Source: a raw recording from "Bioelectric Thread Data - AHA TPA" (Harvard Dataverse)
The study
Bioelectric threads are fibrin threads seeded with human iPSC-derived cardiomyocytes (WTC-GCaMP6f line), meant to carry excitation between pieces of heart tissue. The collection maps threads in vitro and in a perfused rat heart.

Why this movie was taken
It is one of repeated, non-independent trials on a single preparation: two linear engineered heart tissues (upright bars) bridged by a thread (crossbar), day 2 of coupling. This trial is unpaced: no stimuli are on the recorded trigger channel. It was not selected for its content and may be uneventful. Left panel: raw fluorescence, grey, gamma 0.7 (voltage dye di-4-ANEPPS, per the data dictionary). Right panel: -dF/F, 0-5%, black-purple-orange-pale yellow; the dye dims on depolarisation, so bright means depolarised. Change is against a running 2 s resting baseline, lightly smoothed and damped in dim areas. 546 frames of 30 ms, each averaged from 1 ms frames, cover the whole recording (0-16.38 s). Averaging limits the timing of fast spread. Enlarged 3x; µm per pixel unknown. Motion is not corrected, so flicker at edges and texture may be movement, and glow beside tissue may be scattered light. Use of a contraction blocker is not recorded.

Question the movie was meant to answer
Without pacing, what electrical activity, if any, appears in each tissue and the thread, and how are they related in time?

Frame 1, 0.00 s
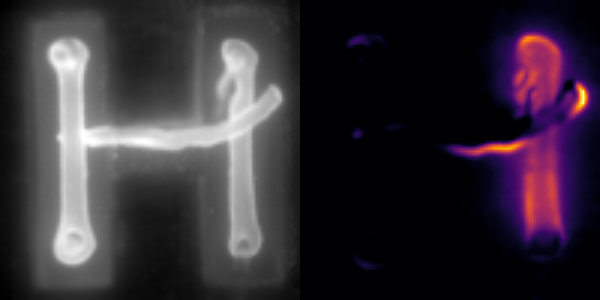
The preparation is a small bridge of living heart muscle: two linear engineered heart tissues joined by a fibrin thread seeded with human iPSC-derived cardiomyocytes. In such immature myocytes, pacemaking is common. A cell that reaches threshold opens its sodium and calcium channels, and gap junctions pass the current to its neighbours, so a connected tissue fires as one. Calcium entry sustains a plateau of a few hundred milliseconds and triggers contraction. With no pacing, the recording asks whether each tissue beats on its own, and whether, two days after the thread was laid down, its cells carry excitation across the gap.

The recording opens late in an action potential of the right tissue. The shaft on both sides of the thread is still depolarised, while the crossing is already dim and the far lower end has not yet fired. That order fits a wave that has passed the crossing and is leaving toward the ends, as entry through the thread would produce, but the onset precedes the recording, so the source is only inferred. The left tissue is at rest, with only faint rims at its ends. The thread's remaining signal hugs one edge and the free tip; that pattern suggests displacement by contraction, of the thread itself or of the muscle it lies on, rather than thread cells firing at this moment.

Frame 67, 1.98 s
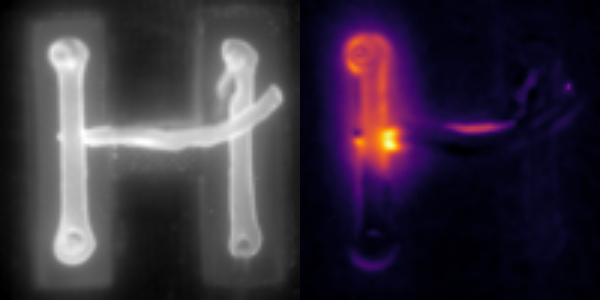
The left tissue is now firing its own action potential while the right one rests. Two muscles out of step could be beating independently, or one could be leading the other through a slow bridge; this frame alone does not decide. The right tissue had repolarised along its shaft by 0.33 s; the patches left at its ends and edges fit a muscle relaxing back into shape. Both tissues then stayed quiet until the left lit up, after 1.65 s.

The left tissue is depolarised from its upper end to just below the thread junction, with the lower shaft still dark. A wave caught travelling downward would explain this, though a lower half that fired first and recovered, or a conduction block, is not excluded. The faint rim spot at the upper end at 1.65 s could be an early focus or just movement.

The strongest signal is at the junction, where it has just spread across the thread's root, so the first thread myocytes are probably firing with their host. Farther along, the thread shows only a bright stripe on one edge and a dark one on the other. That is displacement relative to the resting image, and gives no evidence yet of conduction beyond the root.

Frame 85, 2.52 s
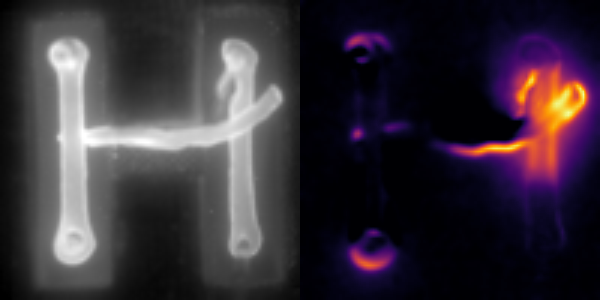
The thread is conducting: the left tissue's beat has crossed it and, very probably, set off the right tissue. As the wave runs down the left shaft, a branch enters the thread at the junction by 2.07 s. It fills the thread's width, advances to the right tissue by about 2.3 s and reaches the free tip by 2.43 s, while the thread behind it repolarises. The two tissues thus fire in sequence, the right shaft about 0.65 s after the upper left shaft, which explains why they looked out of step.

The right tissue is now depolarised around the crossing, its far end still dark, as expected if current enters there. A coincidental spontaneous beat is less likely, but one passage cannot exclude it. The thread wave moves at roughly the left shaft's pace, so its myocytes probably pass current through gap junctions. A short lag at the crossing may reflect a small thread charging a larger tissue. The left tissue has repolarised, top first; its remaining end crescents and the thread's lit edge probably reflect contraction.

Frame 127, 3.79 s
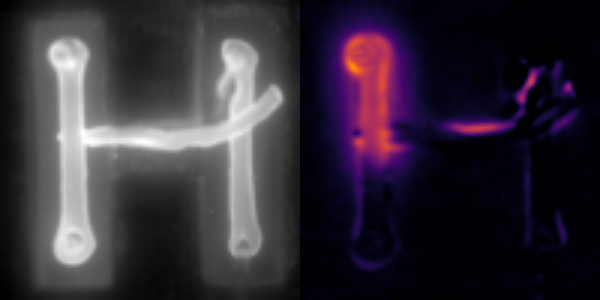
The left tissue is starting a second beat, about 1.8 s after the first and in nearly the same phase as at 1.98 s, so it probably leads as pacemaker. Excitation first shows at 3.58 s on the inner flank of its upper shaft, then fills the upper end and reaches just past the junction. The lower shaft has stayed at rest, so for this beat a lower half that fired first is ruled out and a descending wave is favoured. The upper-end rim spot lingers unchanged between beats, so the similar spot at 1.65 s was probably movement.

The right tissue finished its beat as expected of entry at the crossing: by 2.74 s the wave had reached the far end while the crossing repolarised, and by 3.16 s the shaft was at rest. It has not answered the new beat yet. The thread's stationary edge stripe outlasts any nearby action potential here, so it reflects displacement, not conduction; the wave may just be entering at the junction.

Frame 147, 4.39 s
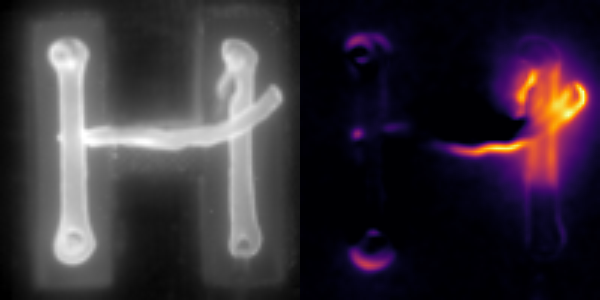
The left tissue's second beat has crossed the thread and is now exciting the right tissue in the same order as the first. This makes a coincidental right-hand beat much less likely and strengthens the case for one-to-one conduction led by the left. The wave runs on to the left tissue's lower end by 4.09 s, confirming descent. Its branch enters the thread by 3.88 s, nears the right tissue by 4.09 s and fills the free tip by 4.30 s, with thread myocytes repolarising behind it.

The right shaft is barely depolarised at 4.30 s, but by 4.39 s excitation extends both ways from the crossing, leaving the lower end dark. That supports entry there, after a delay of roughly 0.1-0.2 s. The small thread driving a larger tissue, or sparse gap-junction contact after two days, could explain it.

The thread's residual stripe has switched edges, so it probably reflects contraction. The left tissue's persistent end crescents probably do too.

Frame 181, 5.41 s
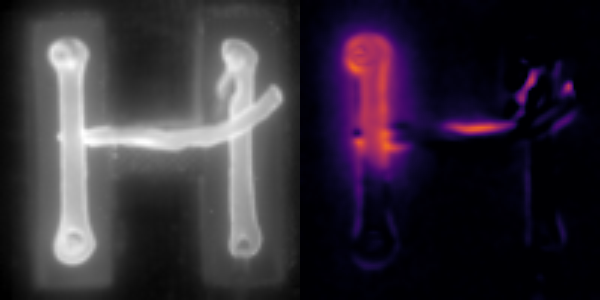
The left tissue has started its third beat from what looks like the same focus, which strengthens the case that it is the pacemaker. Excitation appears on the inner flank of its upper shaft by 5.23 s, about 1.6 s after the second beat arose there. By 5.41 s it fills the upper shaft to just below the junction and is entering the thread's root. The previous interval was about 1.8 s, so the rate may be drifting up, probably through faster diastolic depolarisation in the focal cells.

The right tissue first completed its driven beat. By 4.57 s the wave had reached its lower end while the crossing was repolarising, and by 4.90 s nearly all of the shaft had recovered. Each region thus stayed depolarised for only a few tenths of a second. It is at rest again and has not yet answered the third beat.

The thread's stripe switches edge around 4.72 s as the thread relaxes. The thread is nearly back in place by about 5.0 s, yet the stripe stays while both shafts rest, so it marks the resting thread's offset from the baseline image, not excitation.

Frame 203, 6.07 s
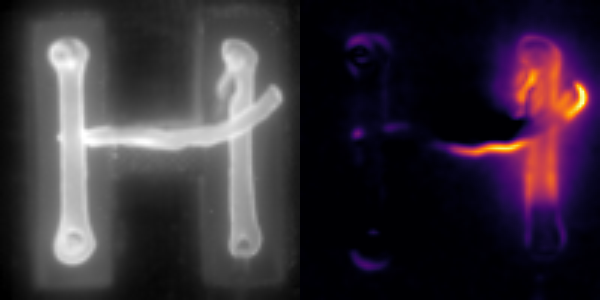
The left tissue's third beat has crossed the thread and excited the right tissue, the third response in a row in the same order. One-to-one conduction led by the left is now the best reading. The wave enters the thread's root by 5.53 s, meets the right tissue by 5.74 s and fills the free tip by 5.95 s, while its branch in the left shaft reaches the lower end.

The right shaft is only beginning to depolarise at 5.95 s, but by 6.07 s excitation has spread both ways from the crossing, sparing the lower end. The entry delay of about 0.2 s thus repeats without failure, so coupling looks slow but sufficient. The thread's larger fractional signal need not mean larger action potentials; it may carry less unresponsive dye.

The thread starts to shift soon after its own myocytes fire, and its stripe has switched edges by 5.86-5.95 s, about when the right shaft first depolarises and so too early for that tissue's contraction. The thread's own contraction, or the left tissue's pull, probably starts the displacement.

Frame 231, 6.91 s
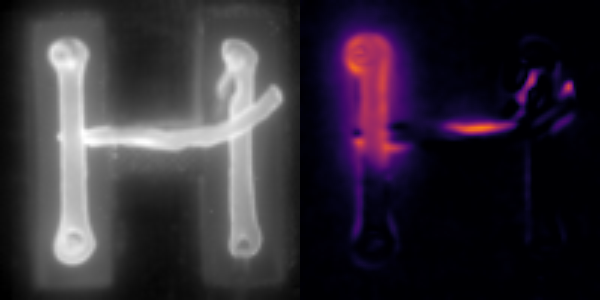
The left tissue has begun a fourth beat from the same inner flank of its upper shaft. Excitation appears there by 6.76 s, about 1.5 s after the third beat arose, and by 6.91 s it fills the upper end, reaches just below the junction and may be entering the thread's root. Intervals have shortened from about 1.8 to 1.6 to 1.5 s, which strengthens the case for an accelerating pacemaker. Faster diastolic depolarisation is probable; warming or light exposure could contribute, but neither is tested here.

The right tissue finished its driven beat as before: the wave reached its lower end by 6.22 s while the crossing repolarised, and the lower shaft recovered by 6.49 s. It therefore rested before the new beat arose, so at this rate it should still be excitable when the thread's wave arrives.

The thread's stripe switches edges around 6.34 s, then holds nearly steady from 6.64 s. It thus again marks the relaxed thread's offset from the baseline image.

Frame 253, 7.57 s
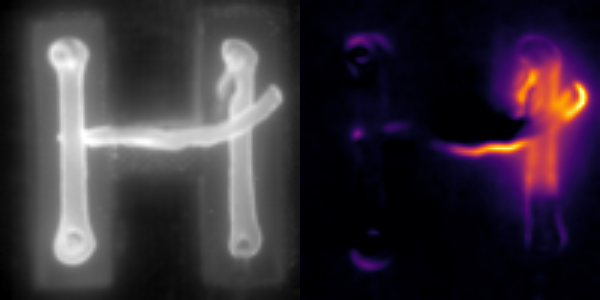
The left tissue's fourth beat has crossed the thread and excited the right tissue, so conduction has held one-to-one for every beat followed from its start. The wave fills the thread's root by 7.03 s, meets the right tissue by 7.24 s and reaches the free tip by 7.45 s, while the left shaft's branch arrives at its lower end. At 7.45 s the right shaft is only starting to depolarise; by 7.57 s it is depolarised both ways from the crossing, with only its lower end dark.

The trip from the left focus to the right shaft has lengthened a little with each beat, from about 0.65 s in the first to 0.73 s in the fourth, while the beat interval fell by roughly 0.3 s. The increase is only about 0.07 s, but it is steady, and the left shaft, the thread and the entry to the right tissue share it. Mild rate-dependent slowing is therefore likely, as expected if myocytes along the whole path recover slightly less between closer beats.

This pattern resembles the opening frame: left tissue recovered with end rims, right tissue depolarised, crossing recovering first. That opening beat was therefore probably driven too, though its onset was not recorded. It came about 2.65 s before the first followed response, so the beats have closed up from a longer gap.

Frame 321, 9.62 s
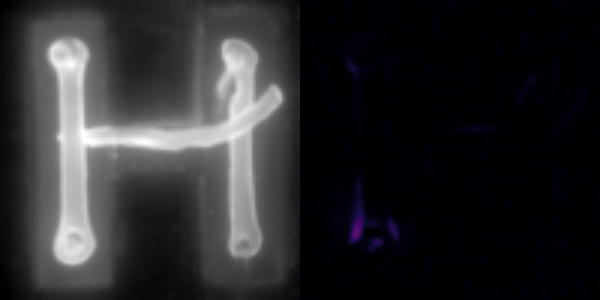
The left pacemaker has paused, and the whole bridge has fallen silent with it. The right tissue first finished its driven fourth beat, with only its lower end still depolarised at 7.90 s and its shaft at rest by 8.27 s. At the recent 1.5 s interval, a fifth beat was due around 8.3 s, but neither shaft nor thread fires through 9.29 s. The steady acceleration I inferred therefore does not hold; the rhythm is irregular. The focal cells may have failed to reach threshold, perhaps hyperpolarised by sodium pumping after faster firing, or their impulse may have failed to exit.

The right tissue produced no escape beat, which supports its being a follower here, though recent driving could suppress a slower pacemaker.

At 9.62 s faint patches outline the left tissue's outer lower flank and lower end. The dye there has not actually dimmed: its raw fluorescence stays level to about 0.1%, so the patches reflect a small shift in the reference image rather than a new focus. The bridge is still at rest. The thread's stripe has faded, as expected if the resting baseline has caught up.

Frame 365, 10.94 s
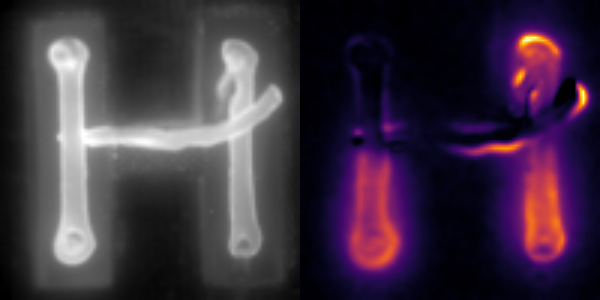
The left tissue has resumed firing from a new site: its lower end now leads, and the wave climbs instead of descending. Excitation starts on the outer lower flank at about 9.85 s. The lower half is depolarised by 10.07 s; by 10.28 s it has recovered while the wave passes the junction into the thread's root, and by 10.49 s it reaches the upper end. So the earlier upper focus is not the only pacemaker.

The thread carries this reversed wave equally well, taking about 0.3 s from root to right tissue as before and arriving by 10.49 s. The right shaft is excited around the crossing by 10.73 s, then toward both ends, so entry there does not depend on the wave's direction in the left.

The outer lower flank fires again at 10.73 s, and by 10.94 s the lower half is again depolarised, only about 0.9 s after its previous beat. Faster automaticity or triggered firing is probable; local re-entry is not excluded. The thread now faces a much shorter interval, testing its recovery. The faint lower-end patches seen before the first of these beats brought no real dimming until that beat began, so they were not an early focus.

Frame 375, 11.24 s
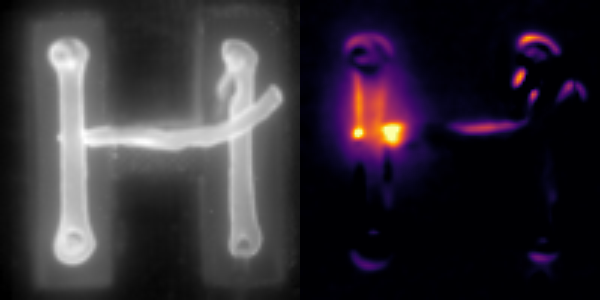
The lower-led beat has climbed the left tissue and is only now breaking into the thread, with a visible hesitation at the junction. Excitation reaches the junction by about 11.00 s and is above it by 11.09 s. By 11.15 s most of the lower shaft has repolarised, yet the thread's root stays dark through 11.18 s and fires only by 11.24 s. Counting from the same lower-half state, the previous beat had entered the root within about 0.2 s; this one takes up to 0.3 s.

At this roughly 0.9 s interval, thread myocytes may be only partly recovered, with fewer sodium channels available, so the shaft must supply current for longer. Contraction masking the root's first signal could exaggerate the delay.

The right tissue has meanwhile completed its driven beat: the crossing recovers by 11.03 s and the lower shaft by about 11.18 s. It should be near rest if the wave arrives. The thread's distal stripe probably still reflects displacement, so onward conduction is not yet shown.

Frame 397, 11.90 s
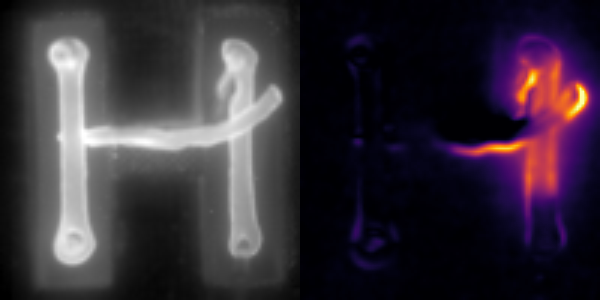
The short-interval beat has crossed the thread and excited the right tissue, so conduction stays one-to-one even about 0.9 s after the previous beat. The depolarised stretch leaves the root, fills mid-thread by 11.45 s, meets the right tissue by 11.57 s and the free tip by 11.78 s, with the myocytes behind it recovering. Root to right tissue takes about 0.34 s, against 0.30 s before. The right shaft, just starting to depolarise at 11.78 s, is depolarised both ways from the crossing by 11.90 s.

Together with the late root, this suggests slower conduction in incompletely recovered myocytes. The thread's entrance adds the most, about 0.1 s, but the left shaft also carried this beat more slowly, climbing from lower to upper shaft in about 0.43 s rather than 0.35 s. The path delays the early beat rather than blocking it, so the right tissue's interval, about 1.1 s, exceeds the left's 0.9 s.

The left tissue meanwhile finished at its upper end by 11.69 s and is resting. Another lower-end beat at 0.9 s spacing was due near 11.7 s and did not appear, which weighs against sustained re-entry. The thread's stripe has again switched edges behind the wave, consistent with its own contraction.

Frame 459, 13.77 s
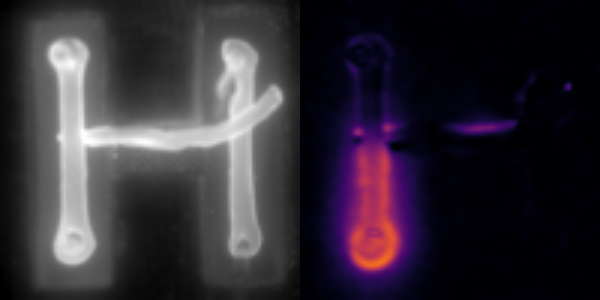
The left tissue has fired again from its lower end, ending a pause of about 2.8 s between matching lower-half states. The lower shaft is depolarised up to the junction, while the upper shaft and right tissue rest. This third lower-led beat suggests the pacemaker has shifted rather than briefly misfired. Such a long gap rules out sustained re-entry across it. Sodium pumping after the closely spaced pair may have slowed diastolic depolarisation. The usual upper focus also stayed silent, though at its former 1.5-1.8 s spacing it was due by about 13 s after the last wave reset it, so it too is probably suppressed.

Faint lower-end patches at 13.46 s again precede the beat, as at 9.62 s. Raw fluorescence there is again level until the beat starts near 13.55 s, and similar patches lingered as the muscle rested around 12 s without a beat following, so they do not mark an early focus.

The right tissue finished its driven beat at its lower end around 12.20 s, then rested without an escape beat, as a follower would. The distal thread's stripe strengthens by 13.77 s, but the thread has barely moved and its raw fluorescence there is steady. The stripe thus follows the reference image and is evidence of neither a pull nor conduction.

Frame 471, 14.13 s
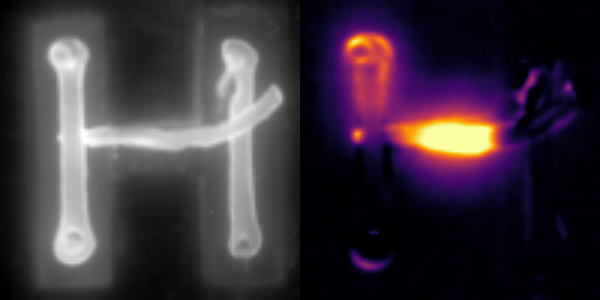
The rested thread is conducting promptly again, which supports the idea that it slowed earlier because its myocytes had not fully recovered. The wave climbs past the left junction by 13.89 s and the thread's root fires by 13.95 s, under 0.2 s after the lower-half state, against up to 0.3 s for the short-interval beat. The front then runs steadily and is just short of the right tissue by 14.13 s, a pace like that of the earlier rested beats. The larger difference thus lies at the thread's entrance, where the step from junction to root takes about 0.05 s instead of 0.15 s. Movement slightly darkens one side of the root before it fires. It did so more strongly in the early beat, but the thread beyond the root also fired late then, so masking cannot explain the whole delay.

The left tissue's lower shaft has repolarised by 14.01 s and its upper end is depolarised by 14.13 s, completing the ascent; the thread's root is already recovering.

The right shaft is still at rest. Paired light and dark streaks around its upper end and the crossing from 14.01 s are more likely displacement or baseline offset than excitation.

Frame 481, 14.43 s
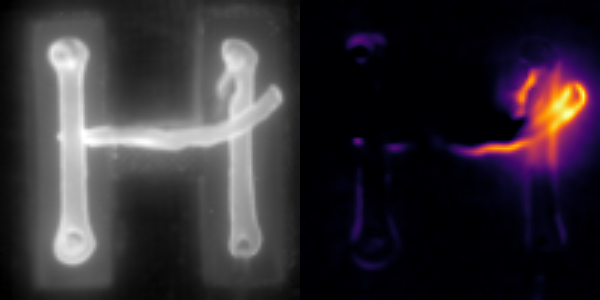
The right tissue is now firing its driven response, so this third lower-led beat has also conducted one-to-one. The wave meets the tissue's near edge by about 14.19 s, crosses it by 14.28 s and reaches the free tip by 14.34-14.37 s, while mid-thread myocytes repolarise. By 14.43 s the right shaft is depolarised both ways from the crossing, with its lower end dark, again after an entry delay of about 0.2 s.

From lower left shaft to right shaft the trip takes about 0.76 s, as in the first lower-led beat (0.75 s), against about 0.95 s for the short-interval beat. This strengthens the case for incomplete recovery slowing early beats. About half of that 0.2 s excess arises at the thread's root; the thread itself (0.30 against 0.34 s) and entry to the right tissue each add a few hundredths of a second.

The left upper end has repolarised. The thread's narrow edge stripe probably marks contraction; the brightening of the right tissue's side strand could be excitation, movement or both.

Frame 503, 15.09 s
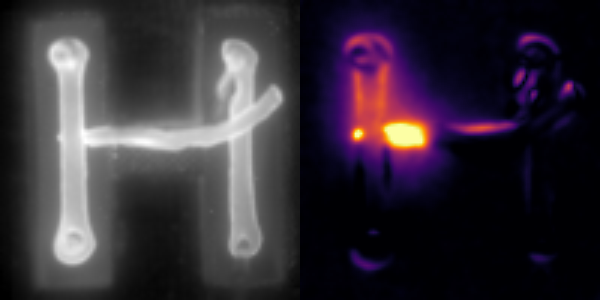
The left tissue has fired a fourth lower-led beat, about 1 s after the matching lower-half state of the third, so the short-interval pair of 10.07 and 10.94 s recurs after the long pause. A second beat tied to the first favours triggered firing, perhaps from calcium-driven afterdepolarisation, or a single local re-entrant turn over a freely accelerating pacemaker; the movie cannot separate these. As before, the early beat arises on the outer lower flank, by 14.55 s, and reaches the junction by 14.76 s.

The junction hesitates again: at 14.97 s the wave is already above it in the shaft while the thread's root is dark. By 15.09 s the root is strongly depolarised, 0.2-0.3 s after the lower-half state, against under 0.2 s when rested. That supports incomplete recovery at the thread's entry.

The right tissue finished its driven beat, its lower end last, and rested by about 14.97 s. The mid-thread stripe changed edges before this wave arrived, so it reflects displacement; onward conduction is not yet shown.

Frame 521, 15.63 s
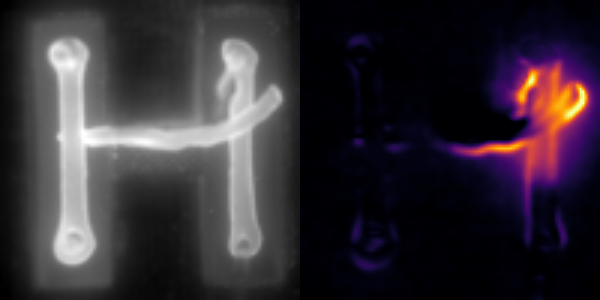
The second short-interval beat has also crossed the thread and is firing the right tissue, so early impulses are delayed rather than blocked. The wave fills the thread to mid-length by 15.18 s, meets the right tissue by about 15.36 s and reaches the free tip by 15.54 s, its myocytes recovering behind it. The right shaft, still largely at rest then, is depolarised both ways from the crossing by 15.63 s.

From lower left to right shaft, the trip takes about 0.95 s, the same as in the earlier early beat and about 0.2 s longer than the rested beats' 0.75 s. About half of the excess lies at the thread's root, with smaller shares in the shaft below it, along the thread and at entry to the right tissue. The left shaft also climbs more slowly, about 0.43 s against 0.35 s, so incomplete recovery probably affects the host muscle as well as the thread. The right tissue's interval is therefore about 1.2 s against the left's 1.0 s: the path to the right tissue spreads early beats apart.

The left tissue has repolarised without a clear third beat so far, again suggesting pairs. The thread's lower-edge stripe probably reflects contraction.

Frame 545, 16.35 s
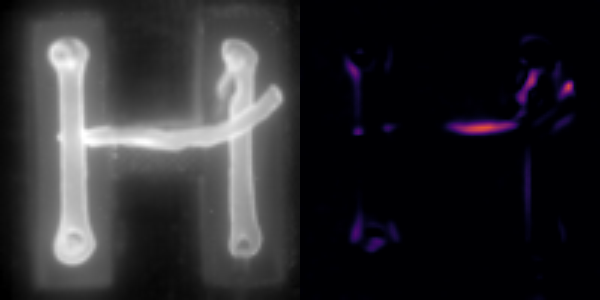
The right tissue has finished its driven beat, and the bridge is at rest as the recording ends. By 15.75 s the wave has reached the upper end and most of the lower shaft; by 15.87 s the crossing has repolarised, and the lower end recovers last, by about 16.11 s. This order again fits entry at the crossing.

The left tissue has not fired a third beat, about 1.6 s after the last lower-half state, again favouring pairs over sustained re-entry. A brief run of afterdepolarisations remains a guess. The right tissue produced no escape beat.

The thread's lower stripe fades as its upper one strengthens and then holds with both shafts resting, so it marks relaxation to an offset position. The side strand's lingering patches are probably movement too.

All eight left beats followed from onset, four upper-led and four lower-led, crossed the thread and excited the right tissue. Conduction from right to left was never tested.

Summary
Myocytes in the left tissue act as the bridge's pacemaker. Their action potentials spread along the shaft, enter the thread and, after about 0.2 s at the crossing, excite the right tissue in both directions. The recording opens late in a right-tissue beat (0.00 s) that recovers in the same order as the later driven ones, so it was probably driven too. The left tissue then fires four descending beats from its upper shaft, seen at 1.98, 3.79, 5.41 and 6.91 s, with intervals shortening from about 1.8 to 1.5 s. Each is followed by right-tissue firing (2.52, 4.39, 6.07, 7.57 s). The bridge falls silent from about 8.3 s until the left tissue's lower end takes over near 9.85 s. It fires two ascending pairs, seen at 10.07 and 10.94 s, then at 13.77 s and about 14.8 s, separated by a pause. The rested thread conducts these promptly (14.13 s) but takes up the early second beats late (11.24, 15.09 s). All eight beats followed from onset reach the right tissue, and everything is at rest by 16.35 s.

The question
The movie answers this clearly for order and partly for mechanism. All three parts fire without pacing: left first, then thread, then right, one-to-one in eight beats. Frames at 1.98, 2.30-2.43 and 2.52 s show the sequence; 13.77, 14.13 and 14.43 s show it most cleanly, because the depolarised stretch fills the thread's width and moves along it. The right shaft fires about 0.65-0.73 s after the upper left focus and 0.8-1.0 s after the lower one. The right tissue never fires alone here, even in pauses, so it behaves as a follower in this recording. That role is not fixed: in another unpaced trial of the same preparation (033), a beat arises in the right lower shaft and crosses the thread to the left. The thread's steady edge stripes and the faint patches at the left lower end before some beats are movement or baseline offset, not excitation. Still open are the exact spread within 30 ms frames and proof that the thread is required, since it was not cut.

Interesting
1. The left pacemaker moves from the upper shaft to the lower end after the silence (6.91 versus 10.07 s). Competing foci may suppress one another. I am confident of the shift, not of its cause. Longer recordings and local ablation of each end would test it.

2. Early beats conduct more slowly. Lower left to right shaft takes about 0.75 s when rested but 0.95 s in both beats that follow at 0.9-1.0 s. About half the excess arises at the thread's root, and the left shaft itself also slows. The four upper-led beats show a milder trend, 0.65 to 0.73 s as intervals shorten. Incomplete recovery is probable, at the root above all; confidence is fairly high for the delay, because trial 035 repeats it, and moderate for the cause, since movement may blur the root's onset. In a trial paced every 0.67 s (045), the left tissue follows every stimulus but the thread and right tissue answer only every second one, so the root may be where block begins. Paired stimuli at graded intervals with a contraction blocker would test it.

3. Lower-led beats come in pairs, then pause. Two similar pairs, about 0.9 s apart, appear in trial 035, so pairing is unlikely to be chance, although a single lower-led beat occurs there too. Triggered firing or a single re-entrant turn could explain it; confidence in either is low. Simultaneous GCaMP6f and voltage mapping, with ryanodine-receptor block, would test for calcium-driven triggering, and faster, denser mapping of the lower end for re-entry.

